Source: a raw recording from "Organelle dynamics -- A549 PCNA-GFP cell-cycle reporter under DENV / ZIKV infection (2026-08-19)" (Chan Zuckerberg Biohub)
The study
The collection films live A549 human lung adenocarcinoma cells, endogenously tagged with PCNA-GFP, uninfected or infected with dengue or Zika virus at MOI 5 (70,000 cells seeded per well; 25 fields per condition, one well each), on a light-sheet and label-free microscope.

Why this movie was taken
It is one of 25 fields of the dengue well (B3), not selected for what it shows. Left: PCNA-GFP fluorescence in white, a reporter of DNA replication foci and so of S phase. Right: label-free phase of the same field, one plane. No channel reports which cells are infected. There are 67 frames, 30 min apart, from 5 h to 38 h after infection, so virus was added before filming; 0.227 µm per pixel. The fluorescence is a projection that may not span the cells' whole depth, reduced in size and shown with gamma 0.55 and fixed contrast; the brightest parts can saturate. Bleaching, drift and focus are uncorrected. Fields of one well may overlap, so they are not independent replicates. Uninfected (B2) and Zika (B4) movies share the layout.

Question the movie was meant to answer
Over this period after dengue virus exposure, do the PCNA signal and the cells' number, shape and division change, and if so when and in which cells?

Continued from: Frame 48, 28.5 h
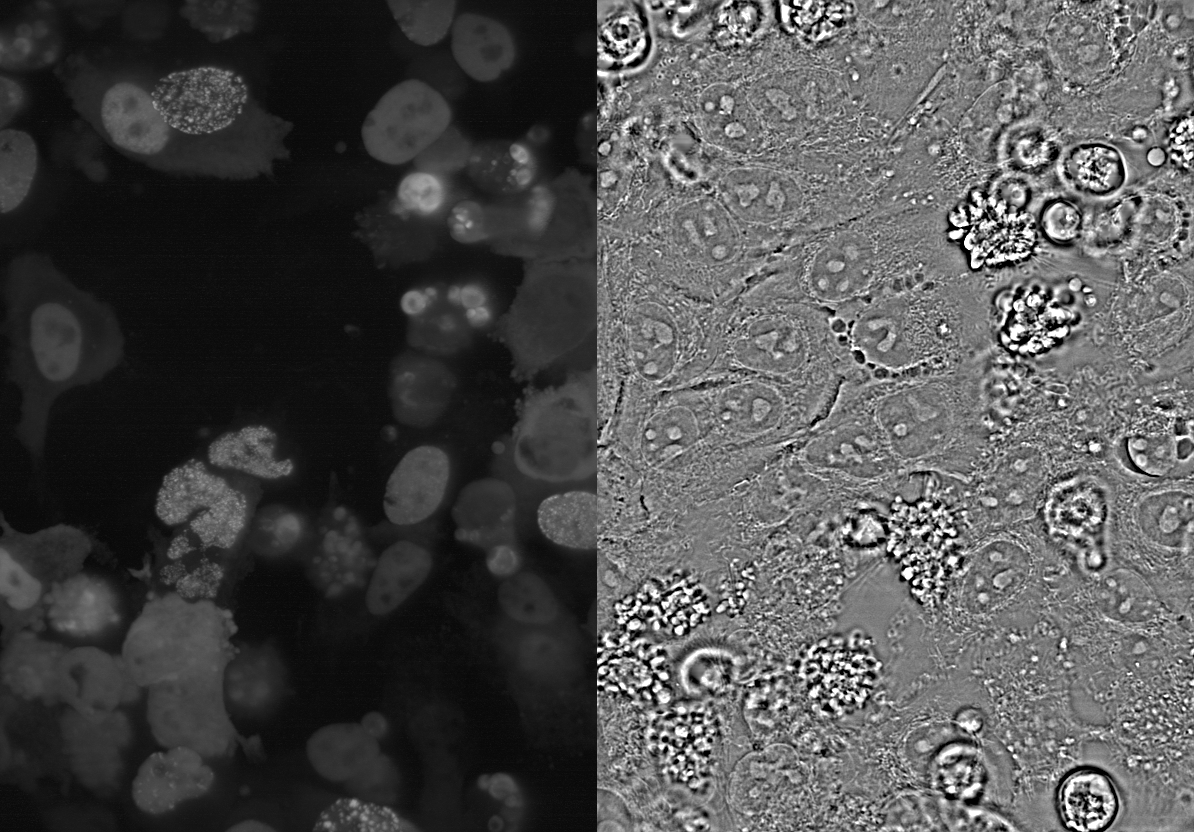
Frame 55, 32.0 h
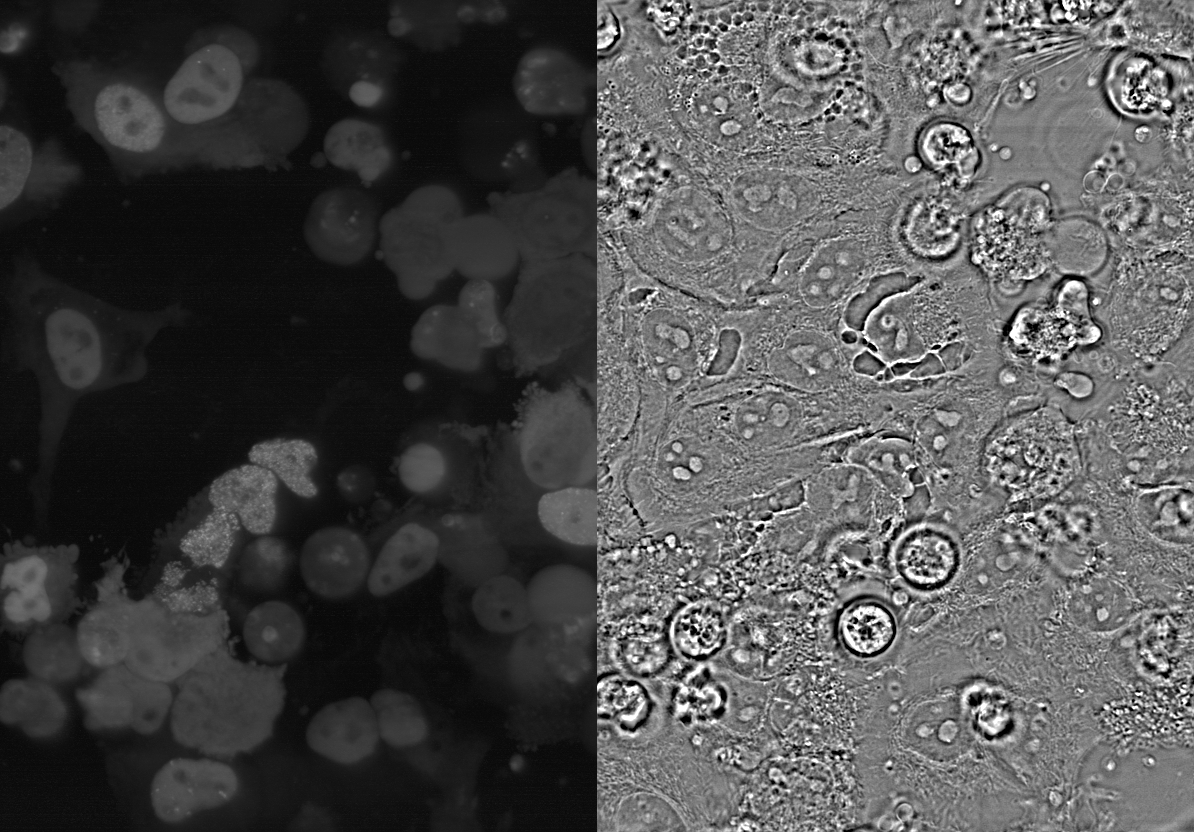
Dying cells now pass from apoptotic collapse to swelling and membrane failure. Where the large bright right-hand nucleus had collapsed, condensed PCNA dispersed by 29.5 h as the blebbing mass swelled into a smooth sphere, then by 31.5-32.0 h put out large clear blebs. That fits secondary necrosis; the preceding condensation argues against mitosis. The crescent nucleus's fragments lasted until 31.5 h, then blurred by 32.0 h.

New deaths continue: a large smooth upper nucleus shrivelled under blebbing, while a central one that had finished S phase shrank to a compact, uniform ball by 31.0 h without visibly fragmenting. I see no clear new mitosis. The daughters cleaved at 27.0 h are flat, but five hours later PCNA is still spread evenly through them, so nuclear recovery has failed or stalled.

The upper-left nucleus coarsened its foci, kept only a few at 31.0 h and was smooth by 31.5 h, completing S phase. The misshapen nuclei keep dense foci after nine hours, which is within the 15 h S phase of the upper nucleus that cleared at 20.5 h, so it need not mean stalling. PCNA-poor central cells mostly survive, but an upper cell's cytoplasm is now foamy with vacuoles, probably stress. Dengue's role remains untested.

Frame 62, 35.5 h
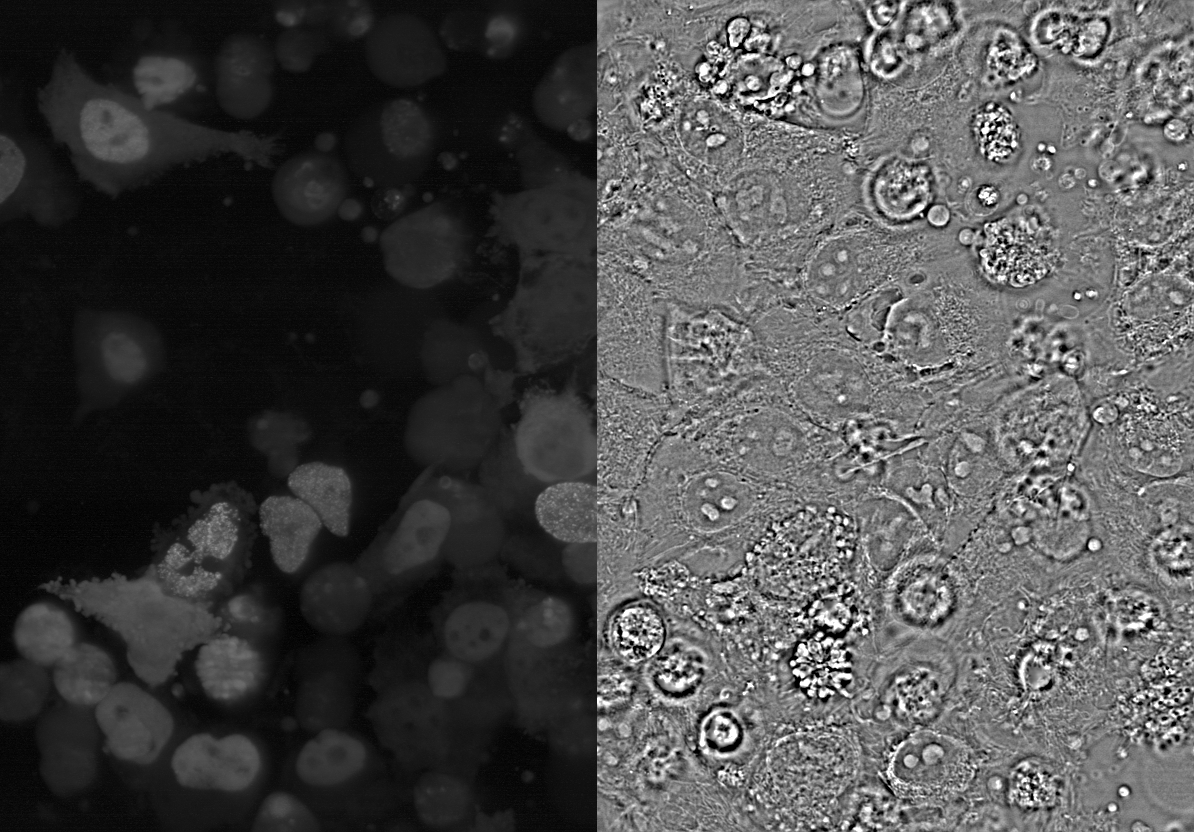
The misshapen replicating nuclei now take separate courses, showing that at least two cells are involved. The lower bodies and their cell pulled away from the upper pair by 34.0 h. That cell became a granular, ruffled mass while its PCNA coarsened into brighter clumps, so stress or early death is possible, as is late S phase. The upper pair keep fine foci in smooth outlines.

Death continues around them. The left-edge lobulated nucleus broke up under blebbing by 33.0 h, and its cell later rounded. A flat left-hand cell withdrew its processes as its nucleus shrank, without visible fragmentation. One of the two daughters cleaved at 27.0 h, whose nucleus had never refilled with PCNA, contracted abruptly at 34.5 h into a blebbing ball. At the upper left, the foamy cell's nucleus, which had finished S phase by 31.5 h, condensed between 35.0 and 35.5 h; vacuolation may have preceded its death.

A right-edge nucleus, focal since about 19 h, dimmed its foci until 32.5 h and showed sharp ones again from 33.0 h, so it is in a long or stalled S phase rather than just starting. I see no clear mitosis. Most PCNA-poor central cells survive. Dengue's role remains untested.

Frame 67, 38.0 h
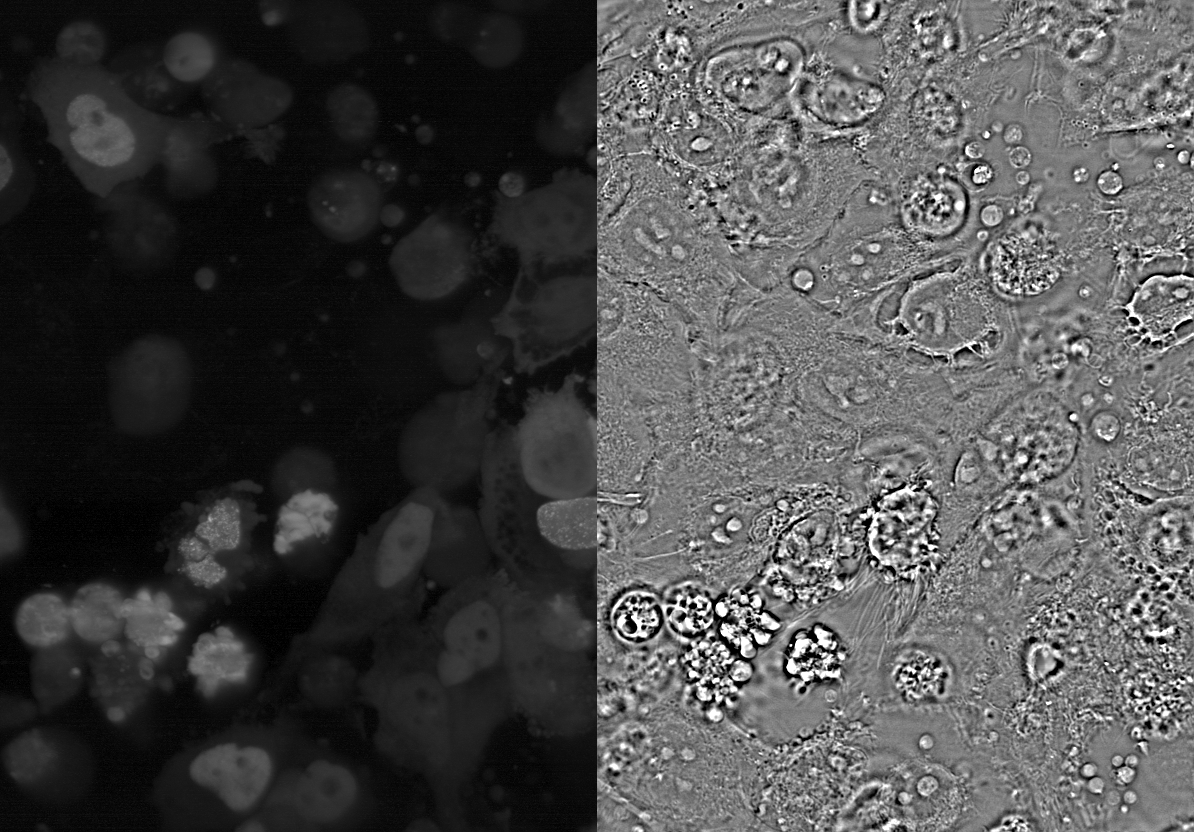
The upper pair of misshapen nuclei finally dies, and only after leaving its replicating pattern. Their foci faded to smooth PCNA by 37.0 h, so the clamps were unloaded, through S-phase completion or collapse of replication. By 37.5 h both nuclei had crumpled into one lobulated mass inside a single blebbing cell. That fits apoptosis of a binucleate cell. The lower clumped bodies persist without that collapse.

Nearby, the second daughter of the 27.0 h division, also still filled with PCNA, contracted into a blebbing ball by 36.5 h, two hours after its sister. A smooth lower-left nucleus shrank and fragmented by 37.5 h. The shrunken left-hand nucleus instead lost its boundary by 36.5 h, its dim PCNA spreading without refractile rounding, which suggests membrane failure rather than mitosis. Swollen upper-left remains fit secondary necrosis.

The field ends with no clear mitosis, a few intact nuclei and many flat PCNA-poor survivors. On the right, daughters of the 22.5 h division survive with PCNA still throughout. Uninfected fields filmed alongside remain flat, replicating and dividing, which supports delayed dengue injury without identifying the infected cells.

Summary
PCNA, the DNA polymerase clamp, tracks the cell cycle in these A549 cells: foci mark S phase, a smooth nuclear signal G1 or G2, and spread through a rounded cell mitosis. From 5 to about 12.5 h the layer cycled vigorously. Nuclei gained fine foci, concentrated them into coarse late-S clusters, then often unloaded them within 30 minutes; one S phase ran from 5.5 to about 20.5 h. Rounded cells usually cleaved within about an hour, and most daughters respread and reimported PCNA within about two. The first likely apoptosis came at 13.0-13.5 h, with more from 16 h, while neighbours still replicated and divided. Deaths rose sharply around 25-28.5 h, striking cells in S phase, in apparent G2 and never seen to replicate. Dying cells blebbed and condensed or fragmented their nuclei; some later swelled, which fits secondary necrosis. The last clear mitosis was in metaphase at 26.5 h and cleaved by 27.0 h; its daughters never refilled their nuclei with PCNA and died at 34.5 and 36.5 h. At 38 h debris, swollen remains and few replicating nuclei shared the field with flat, PCNA-poor survivors.

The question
Yes, PCNA, shape and division all change, and the uninfected fields do not follow. About ten nuclei carry foci at 5 h and about a dozen at 20 h, so early replication is not blocked; by 38 h only the right-edge nucleus and one misshapen group do. Rounded, blebbing or granular texture covers about 3% of the layer at 5 h, 14% at 20 h and 32% at 30.5 h. In three uninfected fields it stays at or below 8%, with foci, mitoses and only isolated deaths to 38 h, so light alone is an unlikely cause. A second dengue field reaches 23% by 38 h, when it still holds a mitotic cell, so division is not abolished across the well. A Zika field reaches about 13%. Each condition is one well, and the uninfected fields are sparser, so crowding or well effects remain. Infected cells are unmarked. Delayed dengue injury is the best-supported reading, but which cells it strikes, and whether lost division is arrest or cell loss, stay open.

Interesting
1. Late daughters fail to restore nuclear PCNA. One to two hours after cleavage at 6.5-10.5 h, nuclei were about 2-3.5 times brighter than cytoplasm, and uninfected daughters reached 1.4-2.5 times within 0.5-1.5 h. Daughters cleaved at about 21.5, 22.5 and 27.0 h stayed near 0.8-1.4 for five to ten hours. The ragged 11.5 h pair was already slow. In Huh-7 cells dengue reduces several nucleoporins by 24 h, with evidence for cleavage by its protease [PMC7354628], so failed import is possible; faulty envelope rebuilding is another. Confidence is moderate for the defect (few cells), low for cause. Add an independent nuclear-import reporter, then stain for nucleoporins and NS3.

2. Many PCNA-poor cells outlast brighter neighbours (26.5 and 38 h). They could be less infected, less light-sensitive or in a different cycle state. Confidence is moderate for uneven survival, low for cause, since dim cells' deaths are easier to miss. Track every cell in phase, then stain for dengue envelope or NS3.

3. Misshapen nuclei from faulty or ragged divisions at 9.5 and 11.5 h gained foci almost together by 23 h; the upper pair lost them by 37.0 h and died at 37.5 h. About 14 h of foci is not abnormal here, because tracked S phases took about 15 h in this field and 16 h or longer in uninfected ones. More telling, other nuclei lost or thinned foci early and then died (22-26.5 h and 23.5-28.5 h), hinting at interrupted replication; early chromatin collapse could mimic this. Confidence is low. Pulse with EdU, stain for γH2AX and RPA, and compare stage-specific death rates with uninfected wells.

